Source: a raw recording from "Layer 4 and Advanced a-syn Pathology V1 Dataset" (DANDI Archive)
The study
Alpha-synuclein preformed fibrils, which seed Lewy-like aggregates as found in Parkinson's disease and Lewy body dementia, were injected into mouse primary visual cortex (V1), and neuronal calcium was imaged there in vivo months later. The file does not say whether this mouse got fibrils or was a control.

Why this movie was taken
It is one of many recordings made to follow layer 4 activity 3-6 months after injection; nobody chose it for what it shows, and it may be uneventful. It is a spontaneous activity run at 3 months in a live Scnn1a-Cre:GCaMP8s mouse. Two-photon imaging shows GCaMP8s, targeted mainly to layer 4 excitatory neurons; it brightens when they fire and does not label aggregates. Left: fluorescence, fixed contrast. Right: same field, dF/F against each pixel's 30th percentile in this clip, black 0% to white +111%; fine speckle is noise, embossed edges are tissue motion. The clip is a 59.6 s excerpt: 150 frames, about 0.4 s apart, each averaging 4 raw frames (10 Hz), so fast events are blurred. Frames were rigidly aligned (shifts up to 3 px) and smoothed; bleaching was not corrected. Spatial scale is not recorded; the picture may be rotated or mirrored.

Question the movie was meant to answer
What spontaneous calcium activity, if any, do these neurons show, where in the field, and how is it distributed in time?

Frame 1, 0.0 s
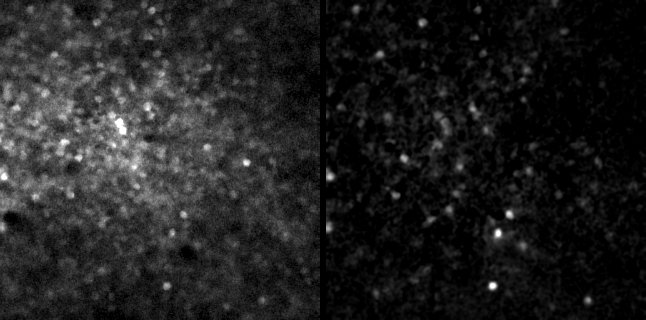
Layer 4 excitatory neurons in this V1 field are sparsely active as the clip opens: a few cells carry raised calcium while most sit near their resting level. These neurons normally receive visual thalamic input and recurrent cortical excitation, and pass activity mainly to layer 2/3. When one fires, calcium enters through voltage-gated channels, binds GCaMP8s and brightens the soma, then is pumped out. Without a driven stimulus, spikes probably reflect ongoing thalamocortical and recurrent activity, shaped by arousal.

Small round somata lie in a diffuse haze, probably neuropil and out-of-focus cells, denser in one part of the field; the dark round gaps are probably blood vessels. Three compact somata in the sparser tissue stand well above their own baselines, with a scatter of weaker ones across the field. By contrast, the brightest adjacent pair in the dense region rises only modestly in dF/F, so their brightness is mostly baseline, from strong expression or persistently high calcium. Active cells are interspersed with quiet neighbours, without a field-wide event.

The recording asks which cells fire, and whether alone or together. Fibril-seeded pathology might alter that pattern, but aggregates are unlabelled and treatment is unknown, so this frame cannot show it.

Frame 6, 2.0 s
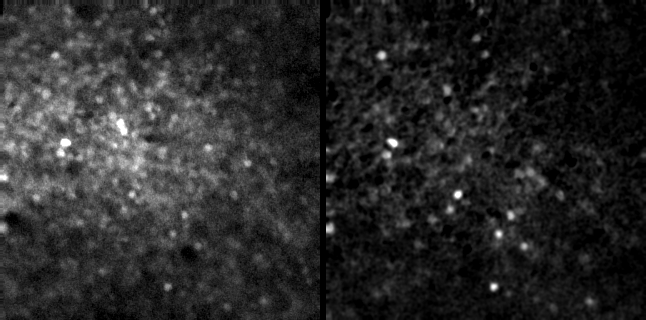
A few more layer 4 neurons begin firing almost together while the others keep their own time courses. Between 1.2 and 1.6 s, one soma in the dense region and another toward its lower edge rise sharply within a single 0.4 s step. By 2.0 s both are still elevated, and a cell touching the first has joined them, while a soma near the upper border of the dense region has climbed more gradually. A fast rise that holds suggests a short burst of spikes loading calcium faster than the cell can clear it.

The two strongest of the initially active cells hold close to their starting level until 1.6 s and then ease at 2.0 s, the lowest one most.

The diffuse haze also rises by about a tenth, which could be shared neuropil input, perhaps with a change in arousal. However, the tissue shifts and softens at the same moment, so a change in focal depth could produce the haze, exaggerate the apparent synchrony and account for that easing. The brightest pair loses its modest dF/F rise, which could reflect the same shift.

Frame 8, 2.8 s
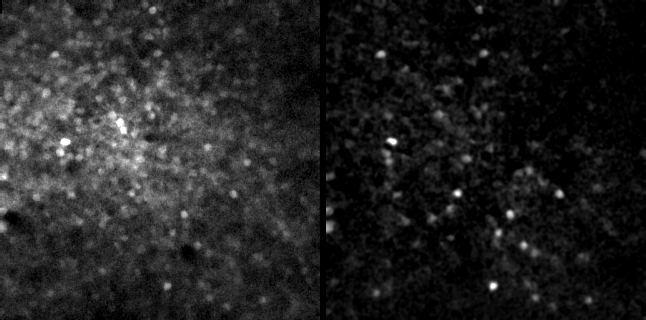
The haze settles back while several neurons stay lit, so layer 4 activity again looks like individual cells on separate time courses. From 2.0 to 2.8 s the diffuse signal falls and somata sharpen together, which fits tissue returning to focus, although a brief neuropil input that ended cannot be excluded. The two cells that rose abruptly earlier stay well above baseline, strengthening the case that they really fired. GCaMP8s signals from single spikes usually decay within several hundred milliseconds, so a plateau lasting more than a second probably needs continued spiking or a large calcium load.

A soma at the far edge of the dense region turns on between 2.0 and 2.4 s and stays up, later than the earlier pair, while a neighbour remains high. One of the initially active cells in the sparser tissue keeps fading, as does the cell touching the brightest responder; calcium clearance probably now outpaces entry there. The lowest active cell instead regains what it lost at 2.0 s, which fits either renewed firing or the return to focus.

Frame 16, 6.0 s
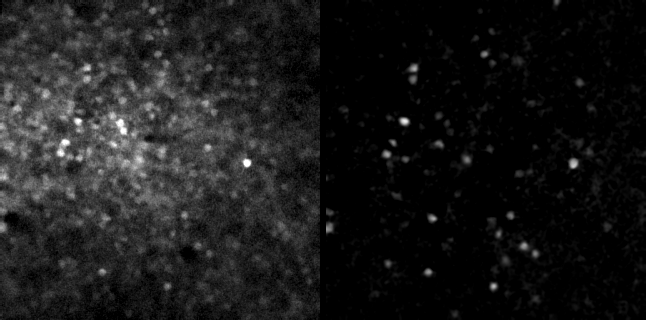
Layer 4 activity passes to a largely different set of neurons while the first set winds down. Between 3.2 and 4.4 s several somata switch on in a loose cluster: one in the dense region, faint at 3.2 s and strong by 4.0 s; a close pair near its upper border, up by 4.0 s; then one low in the sparse tissue and an isolated cell beside the dense region, both strong by 4.4 s. The isolated cell holds its brightness to 6.0 s, so it probably keeps spiking; its modest dF/F suggests that its clip baseline already includes activity.

The brightest early responder and the cell at the dense region's lower edge fade over a second or more, as expected when firing slows and calcium is cleared.

By 6.0 s the diffuse signal and the brightest pair dim together. Shared neuropil input may have dropped, but a focal shift is equally plausible. Some shared drive could explain the clustered onsets, though their staggering argues against one synchronous event.

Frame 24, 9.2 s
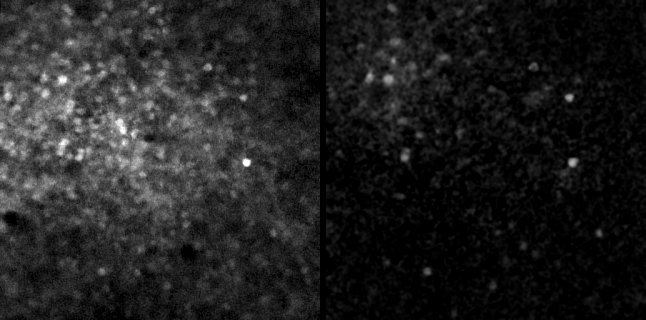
The second set of layer 4 neurons winds down into the quietest stretch so far, then activity passes to a third, smaller group. The diffuse signal sinks to a minimum near 7.2 s and climbs back by 9.2 s, and the number of clearly raised somata falls to about a third, so shared neuropil input may have dropped along with firing. The strongest dense-region soma and the close pair near the upper border lose most of their signal between 6.4 and 8.0 s, and the low cells in the sparse tissue fade more gradually. Fades lasting seconds are slower than GCaMP8s clearance alone, so firing probably tails off rather than stopping at once.

One soma in the upper dense region switches on between 6.8 and 7.6 s and stays raised to 9.2 s, probably through repeated spiking; a close neighbour joins it by 9.2 s. Beside the dense region, a cell that is faint at 8.0 s is clearly active by 8.8 s. The isolated bright cell sags in dF/F by 7.6 s and recovers abruptly at 9.2 s, suggesting renewed firing on a high baseline.

From 8.8 s the haze rises, most around the new upper pair. Local neuropil input could do this, but the somata soften and the tissue shifts by 9.2 s, so a focal change may contribute.

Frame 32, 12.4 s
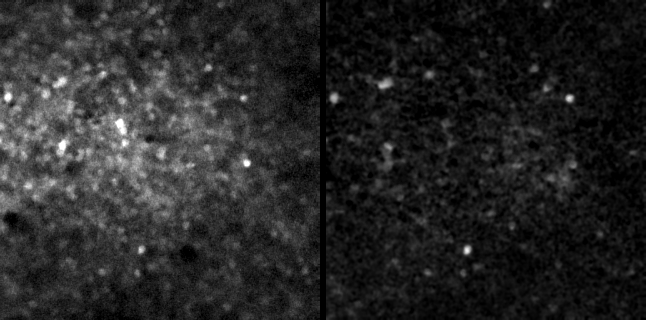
Layer 4 neurons keep handing activity on, with onsets spread over about two seconds rather than arriving together. In the upper dense region, one soma rises from 9.6 s and is strong by 10.4 s, then weakens by 12.0 s. A low soma in the sparse tissue is clearly on by 10.4 s and stays bright to 12.4 s, probably through repeated spiking. A cell at the far edge of the dense region builds from 10.4 to 11.2 s and remains raised.

The upper dense-region soma active since about 7 s gains a touching partner between 10.8 and 11.2 s. The signal then shifts toward that partner, so the first cell is probably clearing calcium while its neighbour fires.

The isolated bright cell eases to about half of its dF/F, as expected when firing slows without ending, while the cell that came on by 8.8 s stays high. The upper haze is gone by 10.4 s, but a patch near the isolated cell persists from 10.8 s. Local neuropil input could explain it, as could out-of-focus cells or a small focal shift.

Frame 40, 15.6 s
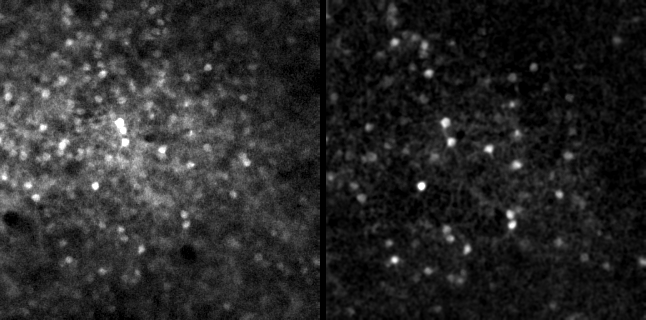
Layer 4 activity broadens into its most widespread episode so far, starting with a clustered step and then building over about three seconds. At 12.8 s about fifteen somata rise within a single 0.4 s sample, and by 13.6 s many are lit across the dense region and the sparse tissue below it. They sharpen together while the haze becomes patchier, so a focal shift probably revealed some of them, and the darkened spot beside the brightest pair also fits displaced tissue.

Cells that then diverge are better evidence of firing. One low in the dense region climbs from 13.2 to 15.2 s and stays high, while an upper one peaks between 13.6 and 14.4 s and declines. One member of the brightest pair rises by 15.2 s, showing that this cell can add calcium to its high baseline. The soma just below it and a close pair at the dense region's lower edge strengthen sharply by 15.6 s.

Earlier responders fade, including the upper touching pair. Shared thalamocortical drive or arousal could raise firing broadly and produce the clustered start, with individual cells then following their own timing.

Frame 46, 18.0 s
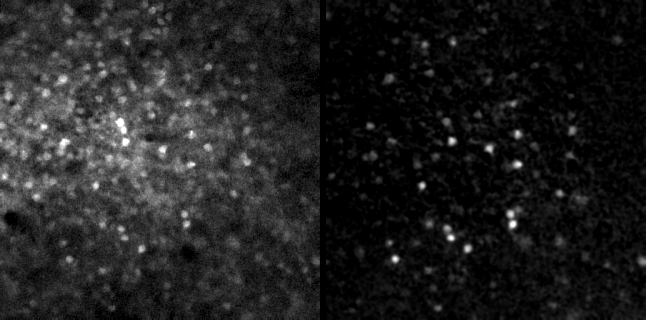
The broad layer 4 episode winds down, but unevenly: some neurons keep their calcium high while others clear it. The upper member of the brightest pair loses much of its signal between 16.0 and 16.4 s, and the strong soma low in the dense region fades mostly after 16.8 s. Upper dense-region cells weaken too.

Against that trend, a compact soma near the upper border switches on by 16.4 s with a faint thin process beside it, perhaps a dendrite, then declines. A cell on one flank of the dense region builds until about 17.6 s. The close pair at the lower edge stays high throughout, and one of the low sparse-tissue somata strengthens to 17.6 s, so these probably keep spiking.

By 18.0 s the haze drops across the field and many cells dim with it. Shared neuropil input may have fallen, but a focal shift could also do this; the cells that faded earlier are the clearer evidence of firing ending.

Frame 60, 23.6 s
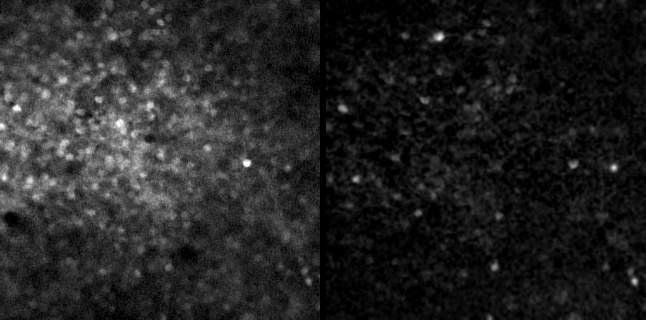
The broad layer 4 episode ends and the field returns to sparse firing, now carried by a few neurons mostly toward the margins. The diffuse signal keeps falling until about 19 s, and the number of clearly raised somata drops from more than twenty to fewer than ten by 20 s. The close pair at the dense region's lower edge and the low sparse-tissue somata fade together from 18.0 to 20.8 s. Other somata stay sharp and new ones brighten meanwhile, so this is probably a shared loss of drive rather than focus alone; falls this gradual suggest firing tailing off, because GCaMP8s clearance is faster.

Far out beyond the dense region's upper border, a soma is strong by 20.0 s and remains raised at 23.6 s, probably through repeated spiking; a weaker neighbour beside it fades. The isolated bright cell brightens abruptly at 20.8 s, lapses, and is active again from 22.0 s, so it fires in short bouts on its high baseline. A cell at the dense region's far edge builds from 20.8 s, one farther out in the sparse tissue is on by 21.6 s, and a peripheral soma by 22.8 s.

At 23.6 s the haze rises as many somata soften, so neuropil input and a focal shift both remain possible.

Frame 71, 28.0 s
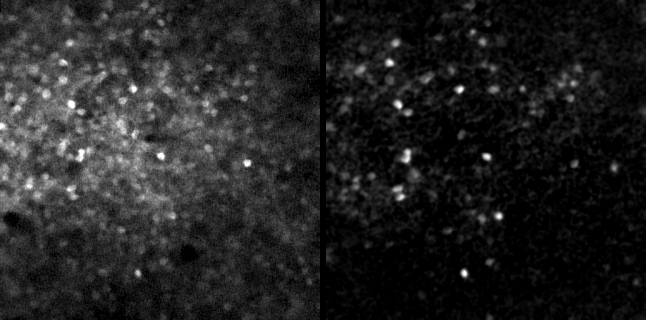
Layer 4 activity swings back into the dense region and builds a second broad episode, recruiting cells over about four seconds. At 24.4 s the haze drops and somata sharpen, so a focal shift may expose some faint cells, but several then diverge. Two upper dense-region somata are strong by 25.2 s and remain high to 28.0 s; one dips near 26.4 s and recovers while its touching neighbour strengthens, which suggests renewed firing rather than one slow decay.

The cell at the lower edge of the dense region is strong by 25.2 s and holds, while a low sparse-tissue soma climbs more gradually to 28.0 s. A touching pair inside the dense region jumps only between 27.2 and 28.0 s, probably a fresh burst in both.

The far upper soma and the peripheral cell fade meanwhile. Shared drive may be regional, but these staggered onsets again argue against one synchronous event. The brightest pair dims near a distorted vessel gap, so tissue displacement could explain that loss.

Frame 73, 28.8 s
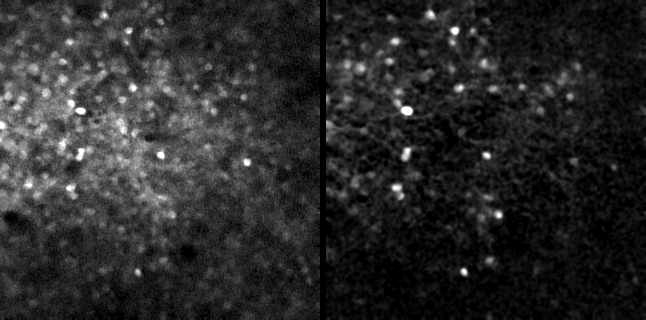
The second broad layer 4 episode continues, but firing shifts between neighbours. In the touching pair in the upper dense region, the partner climbs in two steps, at 28.4 and 28.8 s, to become the strongest responder in the field, while the cell beside it fades. A steep rise continuing across two samples suggests a sustained burst adding calcium faster than the partner can clear it. Their opposite courses argue against focus alone and show that touching cells need not fire together.

Two somata near and beyond the dense region's upper border are strong by 28.8 s but were not at 28.4 s, a near-synchronous onset that could reflect shared input. However, tissue edges emboss and a dark vessel-like gap sharpens near them at that moment, so a focal shift may have helped reveal them.

The pair inside the dense region that jumped by 28.0 s stays high, which fits continued spiking. At the lower edge, one member of the close pair nearly doubles its rise within 0.8 s as the other weakens, a second case of neighbours firing separately.

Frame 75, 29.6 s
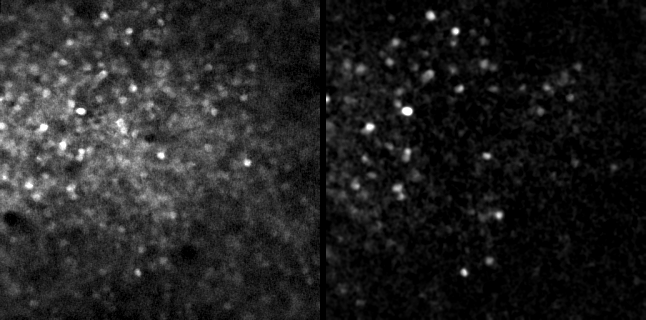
The second broad episode starts to thin out, yet layer 4 still recruits new cells as others quieten. A soma in the dense region, a short distance from the strongest responder, is indistinct at 28.8 s, on by 29.2 s and brighter still at 29.6 s. Its signal first spans an elongated shape and then concentrates at one end, probably two touching cells with one taking over. An elongated signal nearer the upper border, perhaps another close pair, strengthens more gradually. Both rise while most neighbours dim, so focus alone is an unlikely cause.

The strongest responder holds its level, which fits continued spiking. The pair inside the dense region, the close pair at its lower edge and a soma on its flank all weaken, probably clearing calcium as firing slows.

The haze drops and the embossed edges vanish, so a return to focus may contribute to the wider dimming. The two somata near and beyond the upper border outlast that motion, which strengthens the case that they really fired.

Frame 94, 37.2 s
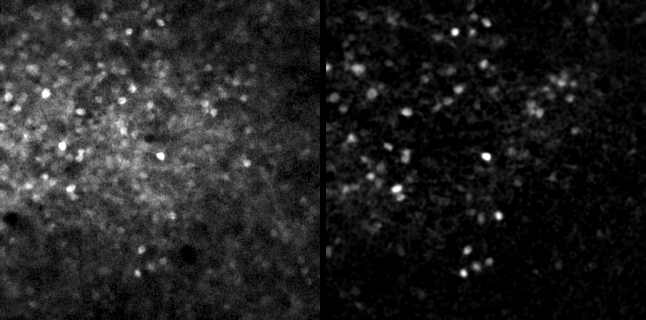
Layer 4 passes through a lull near 32 s, ending the second broad episode, then rebuilds to at least as many active cells, including several earlier participants. The haze peaks near 30.4 s and falls by about a tenth by 31.6 s as many somata dim together. The tissue's fine texture keeps its pattern through that fall, so a drop in shared neuropil activity is likelier than a focal shift, though an overall brightness change cannot be excluded. Against that trend, a soma at the dense region's outer margin is intense by 32.0 s, stays high for about two seconds, then fades mostly between 33.6 and 36.0 s as its firing probably tails off. The strongest responder sags, climbs back near its earlier level at 36.0 s, then drops again, so it probably fires in repeated bouts.

One member of the lower-edge close pair and a soma beside the central vessel gap dim in the lull, then strengthen through 36.0 s and hold. The far upper soma also returns by 36.0 s, while its earlier co-active neighbour manages only a weaker, brief rebound near 33 s, so their previous shared onset was not a fixed pairing.

From 33.6 s, a loose group on one flank rises with diffuse signal around it and persists, which suggests local recruitment and neuropil input, though out-of-focus cells could contribute.

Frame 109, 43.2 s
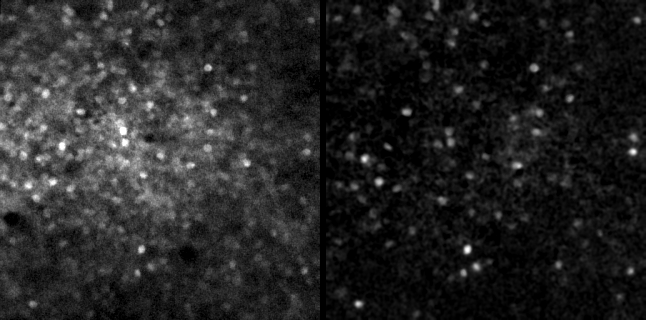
Layer 4 hands activity from the dense region's earlier responders to a more scattered set, including cells far out on the flank. The soma beside the central vessel gap loses most of its signal between 38.4 and 41.6 s, and the lower-edge pair and far upper soma also fade over several seconds, too slowly for calcium clearance alone, so their firing probably tails off. The dense-region soma that was the strongest responder earlier instead climbs again from 37.6 s, holds a plateau from 38.4 to 40.0 s, and only then eases, so it probably kept spiking.

Meanwhile another soma in the dense region climbs from 38.4 s, is strong by 39.2 s and holds. Low in the sparse tissue, one soma strengthens by 41.2 s as its neighbour later weakens, and a distant cell builds from a faint start at 40.0 s. Two neighbouring peripheral somata are on by 42.4 s, perhaps sharing input.

The flank group noted earlier has largely dissolved, but diffuse signal returns nearby from 42.4 s. Neuropil input could explain this, though haze spreading into the sparse tissue also fits a focal shift.

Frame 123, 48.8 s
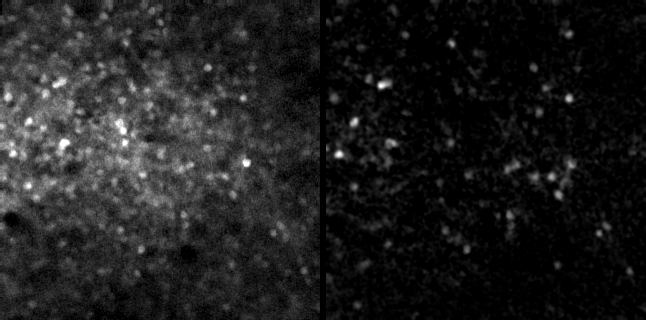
Layer 4 activity turns over again: scattered responders wind down in sequence, then a different set appears at two opposite sides of the dense region. The soma just below the brightest pair strengthens from 43.6 to 44.4 s, holds through about 46 s, then fades, while the pair's own members change much less, another case of close neighbours firing separately. A soma on the dense region's flank rises by 44.8 s and stays strong to 46.8 s, probably through repeated spiking. The low sparse-tissue soma and the two peripheral neighbours instead lose signal over several seconds, so their firing probably tails off.

By 48.0 s one soma at the dense region's outer margin is strong. A nearby touching pair is moderate, then intensifies by 48.8 s as another neighbour joins; the isolated bright cell also brightens then. Local shared input could recruit these margin cells. Weaker flank signals also emerge by 48.0 s, but crescent-shaped signals beside established somata indicate tissue displacement, so a focal shift may have revealed some of this new set.

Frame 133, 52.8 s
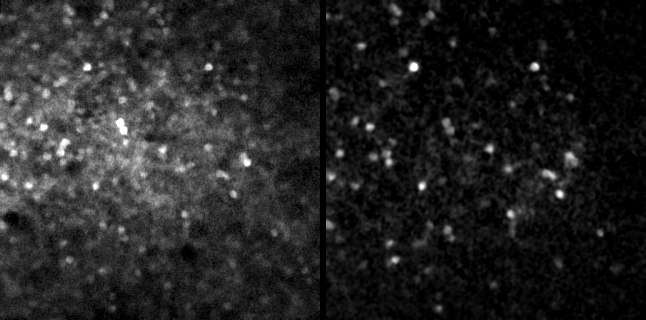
Layer 4 firing moves off the margin cells and into the dense region and its flank, through both gradual and abrupt onsets. The touching pair at the margin holds until about 50.8 s, then loses more than half of its signal by 52.8 s. The outer-margin soma and another margin cell fade more slowly. A close neighbour of the latter is on by 50.0 s, sags by 51.6 s and is strong again at 52.4 s, which looks like a second bout, so the local drive did not end for every cell.

The upper member of the brightest pair jumps within one sample at 49.2 s and eases by about 51 s, whereas its partner gains clear signal only near 52.8 s, showing separate timing in adjacent cells. A soma beyond the upper border jumps by 51.6 s and holds, probably through repeated spiking. Two widely separated dense-region somata become intense by 52.8 s: one was only moderate at 52.0 s, the other indistinct. Their sharpness and the steadiness of neighbours favour real bursts over refocusing.

On the flank, one soma dips around 51.6 s and recovers, suggesting renewed firing. Diffuse signal there from 52.0 s could be neuropil input or a small focal change.

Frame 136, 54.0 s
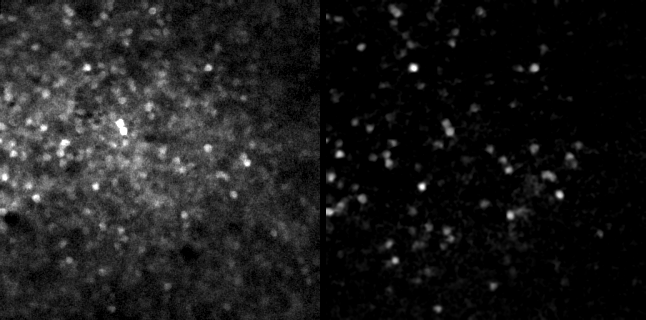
The two dense-region neurons that fired strongly by 52.8 s keep their calcium high through 54.0 s, so both bursts probably continue as sustained spiking; a single brief spike's signal would usually have fallen clearly by now. They hold while the diffuse signal rises slightly at 53.6 s and then drops by about a tenth within one sample. The tissue's fine texture keeps its pattern through that drop, so the likelier cause is a fall in neuropil calcium across the field, meaning shared input withdrawing, rather than a focal shift. In mouse V1 layer 2/3, neuropil signals are coherent over at least 200 μm and vary with brain state [PMC5519560]. An overall change in brightness cannot be excluded.

Around them, firing keeps turning over. A soma at the dense region's outer edge strengthens by 53.2 s, holds, then eases by 54.0 s, a shorter bout. The lower member of the brightest pair rises at 53.6 s and stays up, now exceeding its partner. A dense-region soma that was moderately active and several flank cells instead weaken, although one flank soma remains strong.

Near the vessel-like gap at the outer edge, one soma emerges at 53.6 s and is clear by 54.0 s beside another strengthening signal, which local recruitment could explain. Many faint somata also stand out more, probably because the haze around them has fallen.

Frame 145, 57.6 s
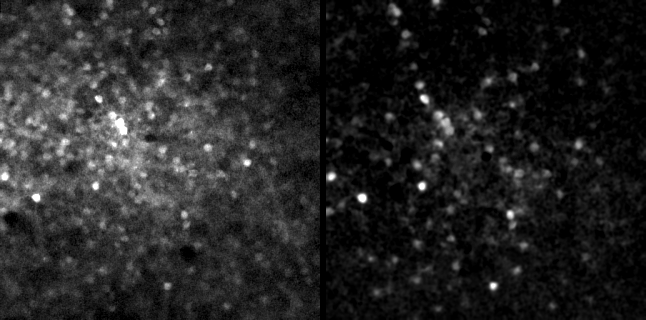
The withdrawal of the diffuse signal becomes a field-wide drop, the sharpest in the clip, and layer 4 then rebuilds activity around the brightest pair. By 54.4 s the diffuse signal is about 16% below its level 0.8 s earlier, the number of clearly raised somata has halved, and recovery takes about three seconds. The loss is deepest in the dense region and the fine texture keeps its pattern, which fits a broad fall in neuropil calcium better than a focal shift; a brightness change from other causes, such as blood absorbing light, remains possible.

Of the two dense-region neurons firing strongly at 54.0 s, the upper one has mostly lost its signal by 56.0 s, whereas the lower sags from 54.4 to 55.2 s and recovers, partly following the field-wide dip but probably with renewed spiking. Against the trend, the isolated bright cell fires a short bout, peaking near 55.2 s.

By 56.0 s a soma near the outer vessel gap and another low in the sparse tissue are strong, and both hold to 57.6 s. A line of somata leading to the brightest pair also emerges. One peaks by 56.8 s and then weakens, while its neighbour becomes intense only at 57.6 s. These opposite courses favour separate bursts over refocusing.

The pair and a touching soma then strengthen together as the haze rises around them. Local shared input could drive this, but new dark patches nearby suggest tissue displacement, so a focal shift may exaggerate it.

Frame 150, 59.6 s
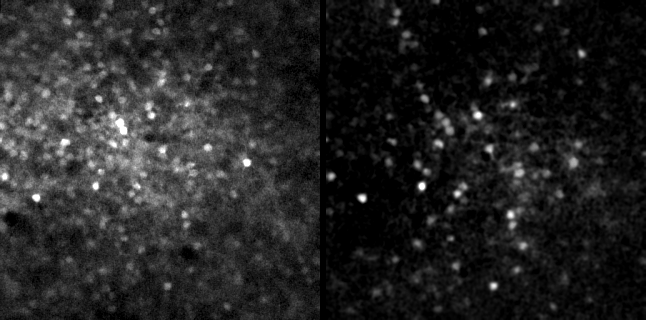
Layer 4 firing starts to leave the brightest pair and passes to nearby cells, yet the clip ends with more raised somata than at any earlier time. The pair peaks at 58.0-58.4 s, then eases through 59.6 s, while the neighbour that was intense at 57.6 s fades after 58.0 s as its firing slows. Just across from the pair, one soma is strong from 58.0 s; the cell touching it flares at 58.8 s and fades, while the first climbs further by 59.6 s. A small group low in the dense region builds from 58.4 s and holds, and the isolated bright cell starts another bout only at 59.6 s. These staggered courses favour separate firing over refocusing, though haze returning on the flank could be neuropil input or a focal change.

Across the minute, firing is distributed and mostly asynchronous cell by cell, with many neurons recurring in bouts lasting seconds. The number active nevertheless rises and falls together: quiet stretches near 7-12 and 19-24 s separate busy ones, and a field-wide drop interrupts activity at 54 s. Shared drive or arousal probably modulates it, but nothing here separates fibril-treated from control tissue.

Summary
Layer 4 excitatory neurons receive thalamic and recurrent cortical input. When they spike, calcium enters and brightens GCaMP8s, and clearance dims it again. Here scattered neurons are active in bouts that, for those with abrupt onsets, typically last 2-7 s. Three cells in the sparse tissue lead at 0.0 s, and a second set follows by 4.4 s. Activity then thins to a quiet stretch (about 7-12 s), broadens with a clustered start at 12.8 s until 18 s, and thins again (19-24 s). From about 25 s it stays widespread, with a lull near 32 s and changing participants, until a field-wide drop at 53.6-54.4 s. It recovers within about three seconds, and the clip ends with the most raised somata of all.

Seeing the movie whole, I would weaken my reading that activity mostly passes between sets, because slow axial movement may have swapped some cells in and out of focus. It is not the whole story: in about three quarters of somata the steepest rise exceeds the steepest fall, as calcium transients do and slow drift in and out of focus would not. Falls to half take about 2.4 s, longer than known jGCaMP8 decays [PMC10060165], so firing probably tails off, or drift prolongs them.

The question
The movie answers partly. These neurons probably show distributed, mostly asynchronous somatic calcium transients. They occur across the field, most often in the dense region, where more labelled cells are visible, and also at its margins and in the sparse tissue. In time, activity is continuous but uneven: about 5-12 of roughly 250 candidate somata are clearly raised in the quiet stretches and 20-39 in the busy ones. One abrupt field-wide change occurs, the diffuse signal falling about 16% within 0.8 s at 53.6-54.4 s while the number of raised somata halves. Tissue texture is preserved and the loss is uneven, so withdrawal of shared neuropil input is likelier than a focal shift, though an overall brightness change is possible. Strongest support for single-cell firing comes from sharp, independent changes at 1.2-2.8, 28.4-29.6, 49.2 and 52.0-54.0 s. Focal shifts leave rates, synchrony and turnover uncertain, and brief spikes may be lost to averaging. Layer 2/3 of somatosensory cortex becomes more active and more synchronous nine months after striatal fibril injection [PMC8643497], but one minute from a mouse of unknown treatment cannot test that here.

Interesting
1. Similar cell sets recur: the upper touching pair and several margin cells at 12.4 and 48.8 s, and low sparse-tissue cells with cells near the brightest pair at 0.0 and near 59 s. The second recurrence extends to tissue without bright cells, as a returning focal plane would produce; the first does not, which leaves a recurring ensemble more open. Weakly active cells could blur that test. Confidence is moderate for recurrence and low for ensembles. Multi-plane imaging with a structural red marker, then tests against shuffled timing, would separate them.

2. Adjacent neurons diverge, as at 28.4-28.8 s, at 49.2 s in the brightest pair and at 44 s just below it. They may receive different inputs or differ in excitability. Confidence is moderate, because partial focus changes can mimic this. Faster volumetric imaging with neuropil subtraction, or paired recordings, would test it.

3. The brightest pair stays bright throughout and still shows dF/F rises (15.6, 49.2, 58.0 s), so strong expression, or raised resting calcium with reserve, could explain it. The isolated bright cell differs: it dims to about half between bouts (3.6, 20.0, 47.2 s), so much of its brightness is activity. Confidence is moderate that both respond and low on the pair's baseline. Calcium-independent excitation, a co-expressed red reference or lifetime imaging with a suitable calcium sensor could distinguish these.

